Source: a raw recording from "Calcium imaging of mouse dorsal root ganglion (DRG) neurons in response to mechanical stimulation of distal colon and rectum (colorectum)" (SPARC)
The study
The authors image DRGs ex vivo, still connected to the colorectum, to characterise how colorectal sensory neurons respond to mechanical and chemical stimuli and where they lie in thoracolumbar and lumbosacral ganglia. VGLUT2-Cre mice crossed with Ai95D express the calcium sensor GCaMP6f (brighter when calcium rises) in VGLUT2 neurons.

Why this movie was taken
It is one of many recordings across ganglia, animals and stimuli, not picked for its content. It shows the T13 ganglion of a 16-week female, zymosan group. The stimulus, read from the file name, is probably graded colorectal distension (steps from 15 to 60 mmHg); onset times are not recorded. Only a small share of a ganglion's neurons serve the colon. Top: widefield fluorescence, reduced in size. Bottom: same field, aligned, each spot's rise over its baseline relative to its surroundings (black none, white 4%), lightly smoothed in space and time; it hides field-wide changes, and focus shifts, movement, debris or dust can light it up. 175 frames, 0 to 34.8 s, one in 12 of 2100 kept, so brief events can be missed. Scale not recorded.

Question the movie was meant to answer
Do any neurons in this ganglion change their calcium signal during the recording, and if so where and when?

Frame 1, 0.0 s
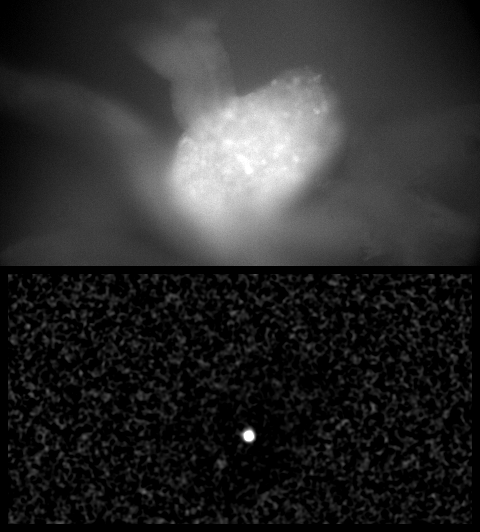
The T13 dorsal root ganglion holds the cell bodies of sensory neurons, each with one axon that splits into a branch to peripheral tissue and a branch to the spinal cord. Here the ganglion is the bright oval packed with round somata, and the dimmer bands joining it are probably its root and nerve. When colorectal stretch opens mechanically gated channels in an afferent's endings, spikes travel up the axon. If they invade the soma, voltage-gated calcium channels open and GCaMP6f in these VGLUT2 neurons brightens, then fades over roughly 1 to 2 s as calcium is cleared (PMC6513768). The probable distension tests which few neurons serve the colon and at what pressure they fire; in the zymosan group, such afferents may be sensitised.

At the start one neuron already stands out. A compact, soma-sized spot near the middle of the ganglion is at least 4% above its baseline, at the lower end of a bright streak of cells in the raw image. Its calcium is therefore probably raised now, from ongoing firing or a response begun before recording. A much fainter soma-sized patch a few cell widths away, toward the broad, blurred end, is just above the flicker and is only a candidate. A single frame cannot separate these causes, nor tie the activity to the colon. Resting brightness elsewhere mostly reflects indicator level and depth, not activity.

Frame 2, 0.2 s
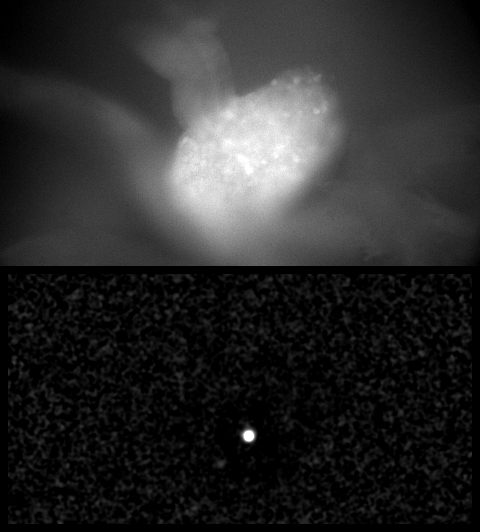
The mid-ganglion neuron keeps its calcium raised, with no visible rise or decay over this 0.2 s. Its soma stays above the 4% ceiling at the same place and size, so any change above that level is hidden. Persistence is expected either way: GCaMP6f and somatic calcium clearance are slow enough that a response already under way would barely fade in this time, and continued firing would hold it up.

The faint soma-sized patch a few cell widths away, toward the broad, blurred end of the ganglion, remains while the surrounding flicker changes pattern. It may be a second neuron with a weakly raised or fading signal, perhaps deeper and blurred by scatter, but temporal smoothing could carry noise across frames, so it is only a candidate. No other neuron switches on.

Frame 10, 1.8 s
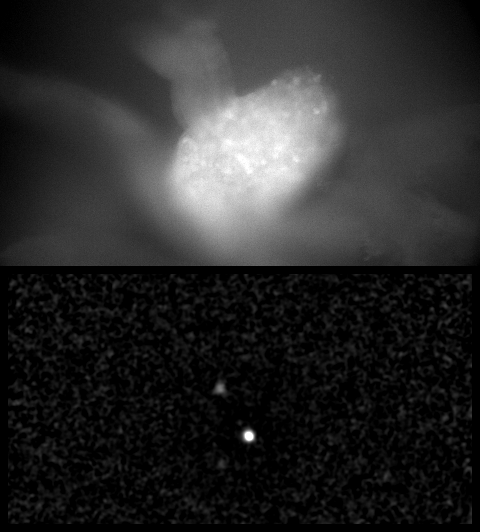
A second neuron is now raising its calcium while the first begins to lose some. The new cell lies near the edge where the upper root or nerve joins the ganglion. It is indistinguishable from noise at 1.0 s, just visible by 1.2 s and brightens through 1.8 s, to perhaps half the 4% ceiling. A single spike normally lifts GCaMP6f in well under this time, so the climb probably reflects several spikes adding calcium, though temporal smoothing also stretches an onset. The ganglion stays in place, which makes movement a less likely cause.

The mid-ganglion neuron's saturated area has shrunk slightly, suggesting its calcium is falling slowly as clearance outpaces entry, although its centre remains above the ceiling. The two cells are therefore out of step, as afferents with separate inputs or thresholds could be, but nothing here ties either to distension.

The weak candidate toward the blurred end persists at the same spot for nearly 2 s, which favours a real, dim source over noise.

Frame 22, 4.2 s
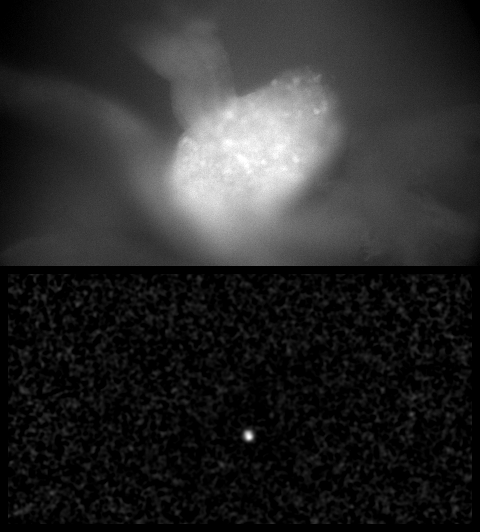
The second neuron, near the root or nerve junction, completes a brief calcium transient, while the mid-ganglion neuron loses calcium and is then topped up by new firing. The second cell peaks at about 2.2 to 2.6 s, just short of the 4% ceiling, then fades steadily and is lost in noise by 4.2 s. A rise of about 1 s and a fall of 1.5 to 2 s fit a short run of spikes followed by calcium clearance and indicator unbinding. It could be a rapidly adapting response or spontaneous firing.

The mid-ganglion neuron falls out of saturation from about 2.6 s and dips below the ceiling at 3.4 to 3.6 s, to about 3.4%, then rises back to the ceiling at 4.0 s and begins to fall again by 4.2 s. Clearance alone cannot reverse a fall, so at least one further spike probably invaded this soma at about 3.8 to 4.0 s. Its long elevation is therefore at least partly held up by repeated firing rather than by one large calcium load.

The weak candidate fades to near noise level, consistent with a dim cell clearing calcium. No new neuron is recruited.

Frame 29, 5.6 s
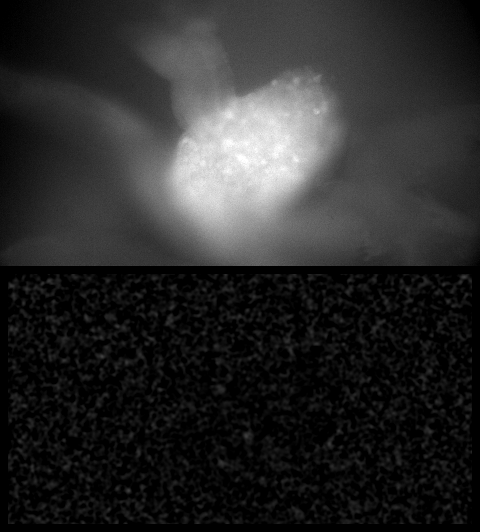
The mid-ganglion neuron returns almost to baseline while a weak calcium transient appears near the root or nerve junction. The mid-ganglion soma fades smoothly from about the 4% ceiling to roughly half by 4.8 s, and is barely above noise by 5.6 s, with no visible second rise. Calcium extrusion, uptake into stores and indicator unbinding would give this kind of decay. It suggests that firing had largely stopped by now, though a few spikes that merely slowed the fall would not show.

The junction cell is probably the second neuron firing again: a soma-sized spot is absent at 4.8 s, clear at 5.2 s, and fading by 5.6 s. This transient is much smaller than the first, perhaps a third of the ceiling, so probably one or a few spikes rather than a longer burst. Repeated brief events would suit intermittent or spontaneous firing, but pressure is unknown here. The weak candidate toward the blurred end remains barely detectable.

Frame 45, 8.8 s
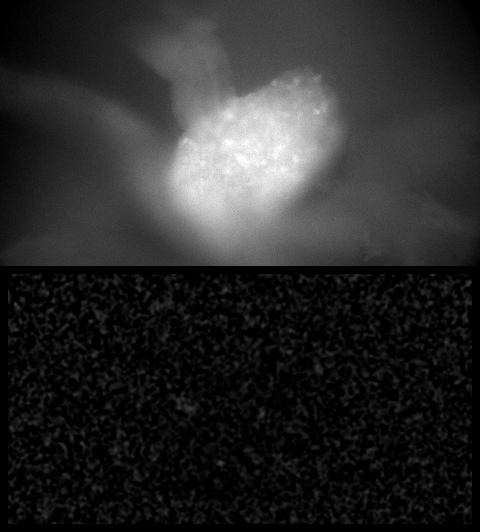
The two clearly active neurons return to rest just as the ganglion is moved slightly, perhaps by the colon. At about 5.8 s the whole ganglion slides by a few hundredths of a soma width and stays there through 8.8 s. A pull from a filling colon could do this, so a pressure step may begin here; if so, both cells' earlier firing came before it.

The mid-ganglion neuron keeps only a trace of signal at 6.2 s, sinks into noise by about 7 s and does not recover, so calcium clearance has caught up with entry. The junction neuron's small second transient is also gone by 6.2 s, which fits a few spikes rather than renewed sustained discharge.

Only weak signals follow. A soma near the ganglion's centre, about three cell widths from the mid-ganglion neuron, rises about 1% at 8.4 to 8.6 s and dims by 8.8 s. A patchy signal at the side margin, farther round from the root junction than the second neuron, flickers at 7.6 to 7.8 s and again at 8.4 to 8.8 s; its uneven shape at a bright edge leaves it a candidate. The dim source toward the blurred end is slightly clearer again at 8.8 s. If pressure has risen, it has not driven strong firing here.

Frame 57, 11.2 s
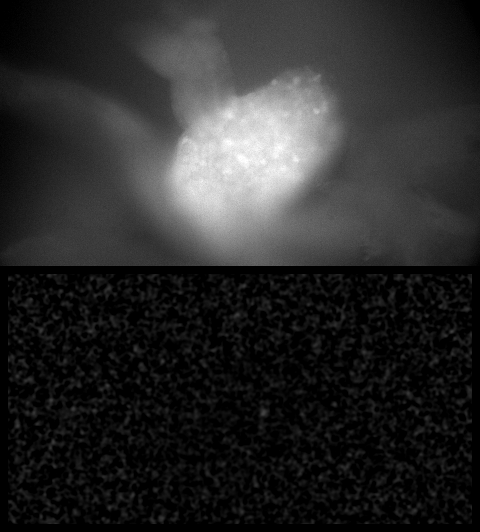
The ganglion stays largely quiet, with a few small calcium rises in separate neurons. The strongest is a soma a few cell widths from the centre toward the tapered end: it appears at 10.0 s, peaks at 10.2 s at a little over 1% and is gone by 10.8 s. That brief course fits one or a few spikes in a cell blurred by depth. A soma near the centre rises from 10.4 to 11.2 s to about a quarter of the 4% ceiling, at the same place as its weak signal at 8.6 s. It lies about three cell widths from the mid-ganglion neuron, so it is a different cell, probably firing slowly and irregularly.

A weak patch among bright cells near the tapered end swells from 8.8 s, peaks at 9.2 s and fades by 9.8 s. The ganglion does not move then, so a small calcium rise is more likely than displacement. The patch at the side margin fades by 9.6 s.

At about 10.3 s the ganglion slides back after roughly 4.5 s displaced. Colorectal distension in this kind of preparation has been given in 5 s steps (PMC6513768), so this was probably the first step, and at most it drew weak firing from a few cells.

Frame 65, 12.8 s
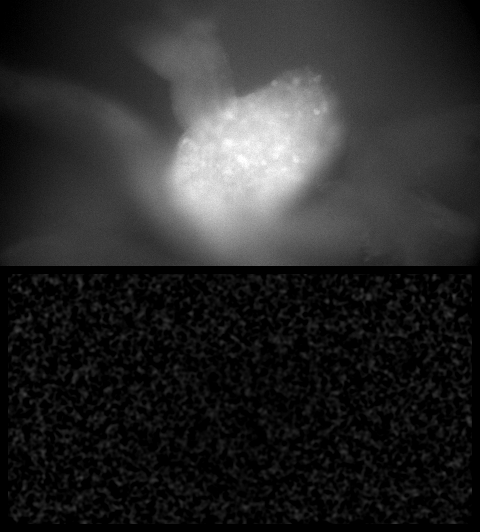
The ganglion falls silent: the weak calcium rise near its centre fades, and no other neuron replaces it. That soma's signal dips at 11.6 s, recovers slightly at 11.8 to 12.0 s and is lost in noise from 12.2 s. Lasting about 1.5 to 2 s with a second small rise, it fits a few scattered spikes better than one spike being cleared, though at this amplitude noise blurs its true start and end.

At about 12.2 s the ganglion slides once more to its displaced position, as it did at about 5.8 s, so a second distension step has probably begun. By 12.8 s, the mid-ganglion and root-junction neurons and the weaker candidates are all indistinguishable from background flicker, which is no stronger over the ganglion than outside it. Most VGLUT2 neurons here are therefore either not firing or firing too sparsely to lift GCaMP6f detectably. Few colonic afferents in T13, or high thresholds, could explain silence at the start of a step; the frames cannot separate these.

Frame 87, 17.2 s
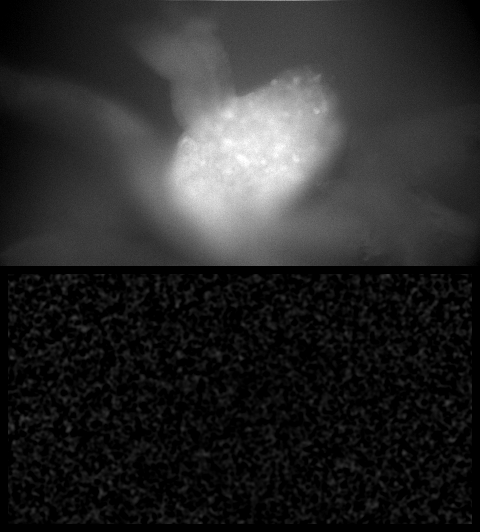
Several neurons fire weakly and at different moments while the ganglion is held displaced, probably by a second distension step. The soma near the centre rises at 13.6 to 14.2 s and again at 15.4 to 15.8 s, at about a quarter of the 4% ceiling. A fainter source beside the mid-ganglion neuron, on its side away from the root, shows at 14.8 to 15.2 s.

The most convincing cell lies toward the broad, blurred end. It gives a small transient at 15.0 to 15.2 s, nearly fades, then a larger one from 15.8 s that peaks near 1% at 16.2 s and is barely detectable at 17.2 s. Two rises with a fall between them fit two small groups of spikes. It sits nearly two cell widths from the dim candidate seen earlier, whose own site stays at noise, so it is another neuron. The root-junction neuron also rises at its usual place from 16.0 to 16.6 s, to about 1%, so it is probably the second neuron firing briefly.

The ganglion slides back at about 16.8 s. The overlap at about 16.2 s could reflect increasing colonic drive late in the step, or chance. No strong recruitment follows.

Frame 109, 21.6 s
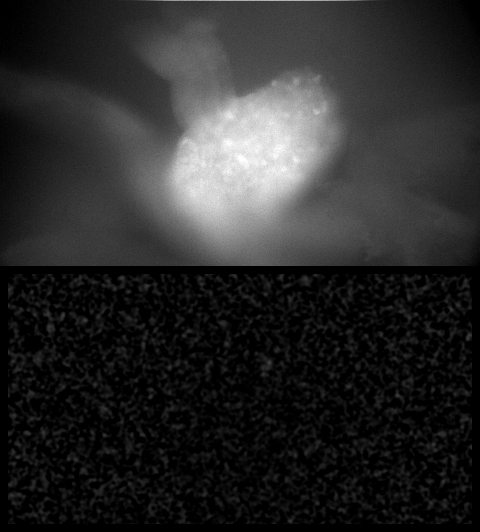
Most of the ganglion stays near rest, with one weak calcium rise just beyond its centre, on the side away from the root. A patch there begins to emerge at about 18.0 s, is clear from 18.2 to 19.6 s and is lost in noise by 20.2 s, at no more than a quarter of the 4% ceiling. It lies where a faint source showed at 14.8 to 15.2 s, so one cell may be firing intermittently. Its rise starts just before the ganglion slides to its displaced position for a third time, at about 18.6 s, so that step cannot have triggered it. A second faint spot, toward the blurred end, comes and goes at 19.2 to 20.0 s and remains a candidate.

At 21.6 s a faint patch appears at the margin between the root junction and the tapered end. It is well away from the earlier marginal candidate, which lay on the other side of the root junction, so it is a new site; one weak patch at a bright edge does not establish firing. The mid-ganglion and root-junction neurons show no renewed response, so the probable third distension step brings no strong recruitment.

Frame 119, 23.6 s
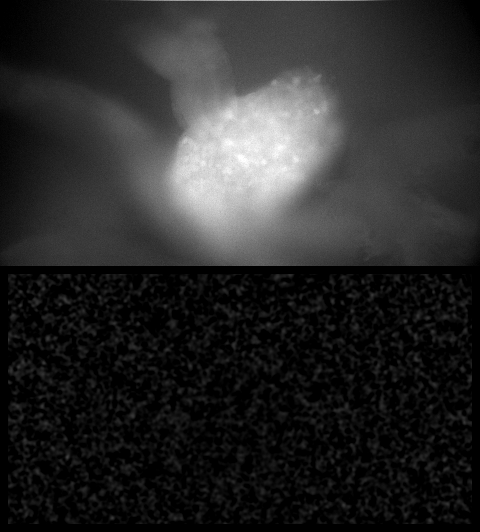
The ganglion stays near rest, and no neuron shows a convincing calcium transient over these 2 s. The faint marginal patch seen at 21.6 s weakens by 22.0 s, returns as a trace at 22.4 to 23.0 s and is gone by 23.4 s. This weak, uneven flicker at a bright edge lacks the smooth rise and decay of the earlier transients, so it cannot be assigned to firing.

The mid-ganglion and root-junction neurons, and the cell just beyond the centre, remain indistinguishable from noise. The small somata stay equally sharp throughout, so focus is steady and loss of focus does not explain the silence. A broad, very faint haze at the side margin at 23.6 s is no stronger than patches outside the ganglion, so it is probably noise.

The ganglion stays displaced until about 23.4 s and then slides back, ending a third period of nearly 5 s. If this was a higher pressure step, it drove no detectable firing in these VGLUT2 neurons over its second half; sparse spikes could still be missed.

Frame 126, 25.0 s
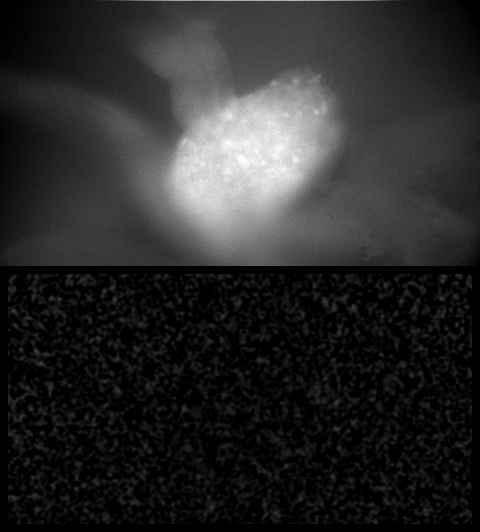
The ganglion remains at rest: no neuron shows a calcium transient that holds its place above noise over these 1.4 s. The broad haze at the side margin does not persist after 23.6 s, as expected for noise. The mid-ganglion and root-junction neurons, and the cell just beyond the centre, also stay silent.

The small somata keep the same sharpness, so focus is steady. At 25.0 s the whole ganglion slides abruptly by several hundredths of a soma width, back to its displaced side. This is the fourth such move, about 6.4 s after the last, so the top distension step has probably just begun. A very faint, diffuse smear near the tapered end in this frame has no soma-like shape and may come from the move.

With no convincing transient since about 20 s, the sampled neurons are probably firing rarely, if at all, in the pause between steps. Ongoing calcium entry strong enough to hold a soma up, as in the mid-ganglion cell at the start, would have been seen.

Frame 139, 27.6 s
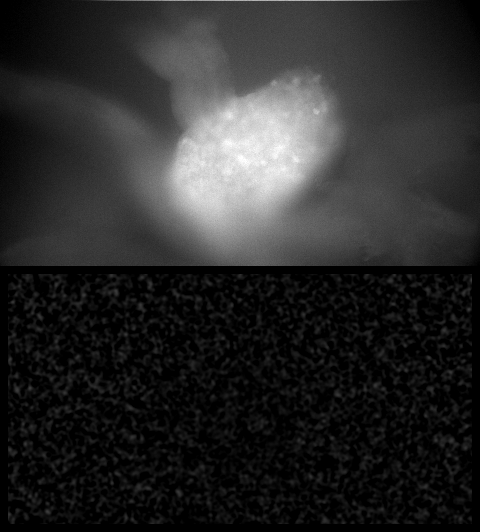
A neuron near the root or nerve junction produces one small calcium rise, and the ganglion then returns to rest. A soma-sized spot emerges there at 25.4 s, holds at about a quarter of the 4% ceiling from 25.6 to 26.4 s, and is lost in noise by 26.8 s. A level held for nearly 1 s, then a quick fall, fits a few spaced spikes better than one spike being cleared. It lies at the second neuron's place, so it is probably that cell again, much weaker than its first transient and closer to its events at about 5.2 and 16.2 s.

Its rise begins within about half a second of the probable fourth distension step at 25.0 s, and it stops while the ganglion is still displaced. A brief response to the pressure change is therefore possible, but this cell also fired before any step, so spontaneous firing fits as well. The displacement itself is an unlikely cause, because the signal ends while the ganglion stays displaced and no similar spots appear elsewhere. The mid-ganglion neuron stays silent.

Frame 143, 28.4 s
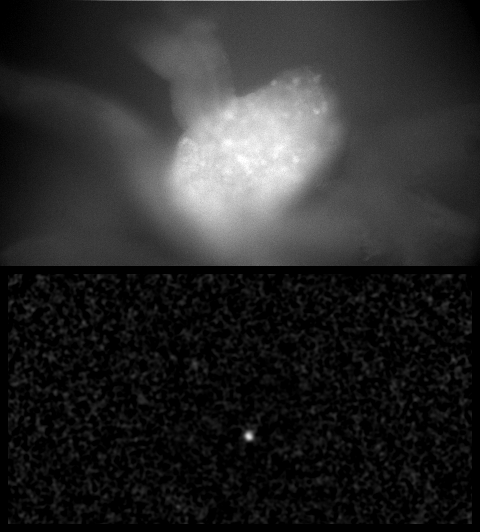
The mid-ganglion neuron, probably the cell active at the start, begins a strong new calcium response. Its soma is barely separable from noise at 28.0 s, reaches about half the 4% ceiling by 28.2 s and nearly the ceiling by 28.4 s, at the same place near the lower end of the bright streak. In similar recordings a single spike usually lifts GCaMP6f by more than 3% (PMC6513768), so one spike or a few closely spaced ones could produce so abrupt a rise by opening voltage-gated calcium channels in the soma. The ganglion holds still and neighbouring bright cells do not light up, so movement or focus change is unlikely.

This cell can thus go from silence to a strong signal within about 0.4 s, after some 20 s with nothing detectable at its site. It fires about 3 s into the probable fourth distension step. A high-threshold afferent responding late in a strong stretch could do this, but so could spontaneous firing, since it was also active before any step. A faint spot at 28.2 and 28.4 s lies outside the ganglion in the root or nerve, several cell widths from the second neuron, which stays silent.

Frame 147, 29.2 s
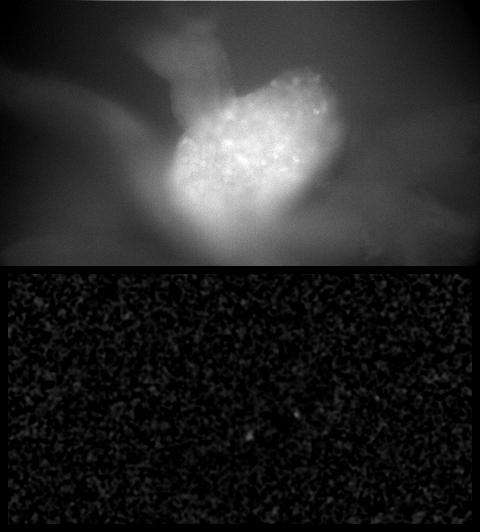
The mid-ganglion neuron stops firing and clears the calcium. Its soma peaks just under the 4% ceiling at about 28.4 to 28.6 s, then falls smoothly to roughly half by 29.0 s and a third by 29.2 s. With no plateau, one spike or a short burst fits better than firing held up by steady pressure, although the ganglion is still displaced as if the colon were distended.

The signal now halves in about 0.4 s, faster than the 0.6 s or so of its fall after 4.2 s. Clearance this quick cannot explain more than 3 s at or above the ceiling at the start of the recording by one calcium load, so continued firing is more likely then, as its second rise at 4.0 s already suggested. The slower early fall could reflect a larger load or a few late spikes.

The faint spot in the root or nerve lasts until 28.6 s and is gone by 28.8 s; it does not lie on the second neuron. At 29.2 s a weak, compact spot appears between the centre and the margin away from the root, on a soma no brighter at rest than its neighbours; one frame is too little to call it firing.

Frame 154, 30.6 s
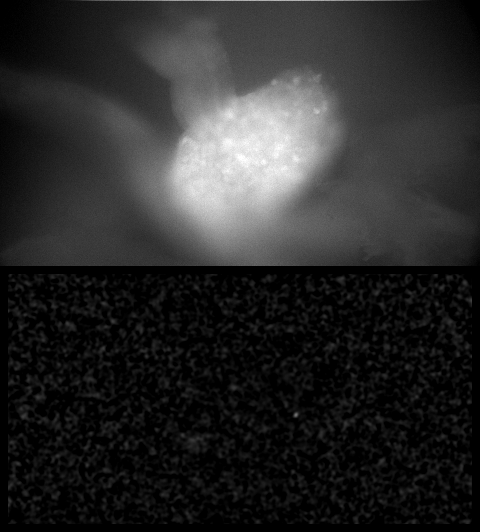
A third neuron, midway between the centre and the margin away from the root, produces a clear calcium transient while the mid-ganglion cell finishes clearing its own. The weak spot at 29.2 s brightens to near the 4% ceiling by 29.6 s, is much dimmer by 30.0 s, and persists weakly at 30.6 s. Its fast rise, slower fall and fixed place favour one or a few spikes over a focus change, since the brighter somata near it do not light up. The spot is more compact than the mid-ganglion cell's, so this may be a smaller neuron or one closer to focus.

The mid-ganglion neuron is lost in noise by about 29.6 s. Its response began about 1 s before this one, and both started late in the probable fourth distension step, so a shared strong stretch could have recruited both at different thresholds, but chance is also possible. The ganglion slides back at about 29.8 to 30.0 s, when pressure probably falls.

From then a diffuse haze, wider than a soma, grows toward the broad end of the ganglion and is clear at 30.4 to 30.6 s. It is not at the site of the faint haze of 23.6 s. It could be a deep, blurred cell or an effect of the slight movement.

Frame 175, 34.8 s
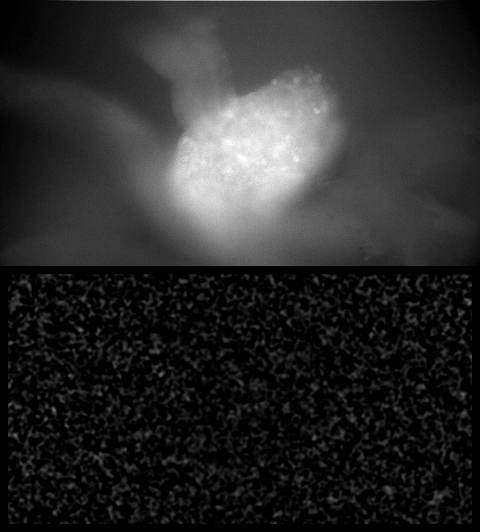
The third neuron, midway between the centre and the margin away from the root, gives a second calcium transient and then goes silent, leaving the ganglion at rest as the recording ends. Its soma has fallen to under half the 4% ceiling at 30.6 s, climbs again to about three quarters of it at 31.0 s, and is lost in noise by 32.0 s. Clearance alone cannot raise calcium, so at least one further spike fired, about 1 s after the ganglion slid back. This second response therefore probably came after the top pressure step had ended, as an after-discharge or spontaneous firing.

The haze toward the broad end holds until about 33.4 s and is gone by 34.0 s, while the ganglion keeps its new position. A signal that fades although the position does not change fits a deep neuron blurred by scatter better than movement, but it remains a candidate. The stronger flicker at 34.8 s covers empty regions too, so it is noise rather than recruitment.

Over the recording, three neurons gave clear transients, at different times, and the mid-ganglion and probably the root-junction cell responded repeatedly. The strongest early activity came before the first probable step, so spontaneous firing is likely for part of it; the late responses could be sparse colonic input.

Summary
DRG neurons carry spikes from peripheral endings toward the spinal cord. When spikes invade the soma, voltage-gated calcium channels open and GCaMP6f brightens, then fades as calcium is cleared. In this T13 ganglion most VGLUT2 neurons gave no detectable response, and three gave clear ones. The mid-ganglion neuron was already active at 0.0 s, dipped below the 4% ceiling at 3.4 to 3.6 s, rose again at 4.0 s and sank into noise by about 7 s. The root-junction neuron peaked at 2.2 to 2.6 s, with small events near 5.2, 16.2 and 25.6 to 26.4 s. From about 7 to 28 s there were only weak rises, the clearest near the centre (8.6 to 15.8 s), toward the tapered end (10.2 s) and toward the blurred end (16.2 s). The mid-ganglion neuron then fired again, peaking at 28.4 to 28.6 s, and a third neuron peaked near 29.6 s and again at 31.0 s. All were at rest by 34.8 s.

The ganglion also shifted by a few hundredths of a soma width during four periods of nearly 5 s: about 5.8 to 10.3, 12.2 to 16.8, 18.6 to 23.4 and 25.0 to 29.8 s. Two other distension recordings of this ganglion show the same pattern and a shear recording does not. These periods probably mark the pressure steps, which were 5 s long in an earlier study with this method (PMC6513768).

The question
Yes: at least three neurons change their calcium signal. The mid-ganglion soma is active at 0.0 to about 6.2 s and again at 28.2 to 29.4 s. The root-junction soma responds at 1.2 to about 4 s, and the third soma, midway between the centre and the margin away from the root, at 29.2 to 31.6 s in two transients. The raw image shows the same rises, which supports real signals. The answer is partial for weaker candidates near noise, for the first response's unseen onset and for events between sampled frames. Whether distension drove any response is only partly answered. If the shifts mark the steps, the strong early activity came before any step, and the late mid-ganglion and third-neuron responses began 3 to 4 s into the last one.

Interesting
1. The mid-ganglion neuron gave a long response with a late second rise before the first probable step, then stayed silent through three steps and fired about 3 s into the fourth. It may be a high-threshold afferent that also fires spontaneously. In another distension recording of this ganglion, at a different layer, a soma within about a third of a cell width of this place also started firing late in the fourth step; in a third it did not, and under shear it was silent. Confidence is moderate to low. Repeated steps with logged pressure and spike recording would test it.

2. The root-junction neuron produced one larger transient and several small ones, before, during and after probable steps. This could be spontaneous firing, possibly from inflammatory sensitisation. Confidence is moderate that one cell recurs and low on cause. Long recordings without distension, in zymosan and control mice, and with the nerve blocked by lidocaine, would separate ganglion-generated from peripheral firing.

3. The mid-ganglion and third neurons fired about 1 s apart late in the last probable step, and the third fired again after it ended. A shared strong stretch with different thresholds could explain the first pair; coupling through satellite glia, which increases in mouse DRG after colonic inflammation (PMC4602093), is another possibility. Two cells could also coincide by chance, so confidence is low. Repeated, time-stamped distensions, with and without gap-junction blockers, would test it.

